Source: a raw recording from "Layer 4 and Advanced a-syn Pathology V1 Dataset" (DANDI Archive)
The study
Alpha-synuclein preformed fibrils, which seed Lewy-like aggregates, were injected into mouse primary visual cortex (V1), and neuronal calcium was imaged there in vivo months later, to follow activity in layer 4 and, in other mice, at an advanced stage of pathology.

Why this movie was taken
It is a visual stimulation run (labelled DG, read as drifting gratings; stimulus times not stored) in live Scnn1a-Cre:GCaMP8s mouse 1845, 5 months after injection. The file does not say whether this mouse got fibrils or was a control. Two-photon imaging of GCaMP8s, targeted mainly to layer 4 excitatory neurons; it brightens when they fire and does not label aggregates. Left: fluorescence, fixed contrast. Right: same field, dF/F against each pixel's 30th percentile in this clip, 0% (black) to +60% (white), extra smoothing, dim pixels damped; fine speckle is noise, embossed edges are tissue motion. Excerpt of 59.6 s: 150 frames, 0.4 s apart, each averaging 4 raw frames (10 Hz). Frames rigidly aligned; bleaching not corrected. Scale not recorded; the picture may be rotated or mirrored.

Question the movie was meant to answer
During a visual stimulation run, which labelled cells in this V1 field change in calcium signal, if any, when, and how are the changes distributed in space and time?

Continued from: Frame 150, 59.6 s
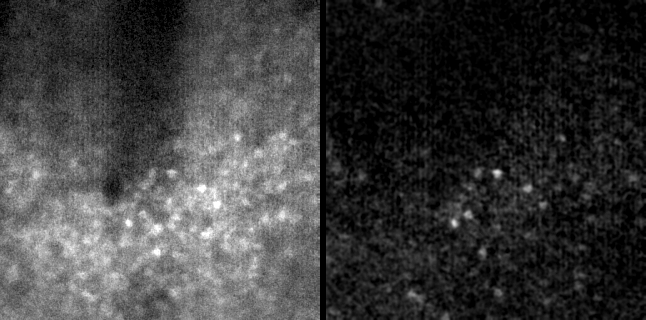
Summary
Layer 4 excitatory neurons receive thalamic visual input, and their spikes admit calcium that GCaMP8s reports as transients. Here fewer than a tenth of the tracked cells were typically raised at once, scattered among many near baseline, and membership changed over seconds. The main event is recurrence: similar sets came back about every 21 s. Many cells of 17.6–21 s returned at 42–45 s, those of 7–8 s at 26–28 and 50–52 s, and those of 34–37 s at 55–58 s. The cell right of the vessel shadow rose at 3.2 s, stayed high to about 7.6 s and re-engaged from 12.4, 17.2, 23.2 and 39 s. Cells rose together at 13.6, 17.6 and 25.6 s, then decayed separately. One cell flared at 37.2–37.6 s against a falling background. A central soma active at 27–32 s was high again from 49.6 to 58.0 s. Two somata jumped from near baseline at 58.8 s.

Field-wide dips (about 2.4–3.2, 5.6, 9.6, 15.6, 21.6, 37.6–38.4, 45.6 and 53.6 s) scaled resting cells, tissue between them and vessel shadow by similar fractions, so they fit a common brightness or focus change better than network silence.

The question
The movie answers this partly. Compact somata changed signal throughout, mostly below and right of the vessel shadow, intermixed rather than in one responding patch. Prominent rises typically lasted about 4 s at half height. The best evidence for firing is cells rising or holding while the background was low or falling: the cell right of the shadow (3.2–5.6 s), the 17.6 s group, the cell below the tip (37.6 s), the central soma (49.6–52.4 s) and the two somata at 58.8 s. Fainter changes and the far-right arc are less secure. Without stimulus times, evoked and spontaneous activity cannot be separated or tuning assigned, and treatment is unknown, so no pathology effect can be inferred.

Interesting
1. The roughly 21 s recurrence is well supported: it appears in every part of the field, and 21 of 30 cells active at 17.6–20.8 s were active again at 41.6–44.8 s, against about five expected by chance. Its cause is open. From 18 s the sets passed in the same order each time, and rises were mostly steeper than falls, as in real transients. But between 12 and 18 s the order ran backward, tissue landmarks changed by a few percent with the cycle, and no such cycle appears in the five other clips examined, four of them grating runs. A repeated stimulus, a slow internal rhythm or slow depth drift all remain possible. Stimulus timing and volumetric imaging with a calcium-independent marker (as in PMC7318612) would distinguish them.

2. Some cells stay raised for several seconds, notably the central soma from 49.6 s. Sustained grating responses, repeated bursts or slow calcium clearance could explain this; jGCaMP8s itself rises fast but decays slowly among its family (PMC10060165). Prolonged signal is fairly certain; its cause is not. Cell-attached recording with stimulus timing, compared between fibril and control mice, would test it.

3. Near-synchronous onsets at 17.6 s precede divergent decays. This suggests shared drive with separate spiking (moderate confidence). Repeated gratings with running and pupil recordings could separate visual drive from arousal.

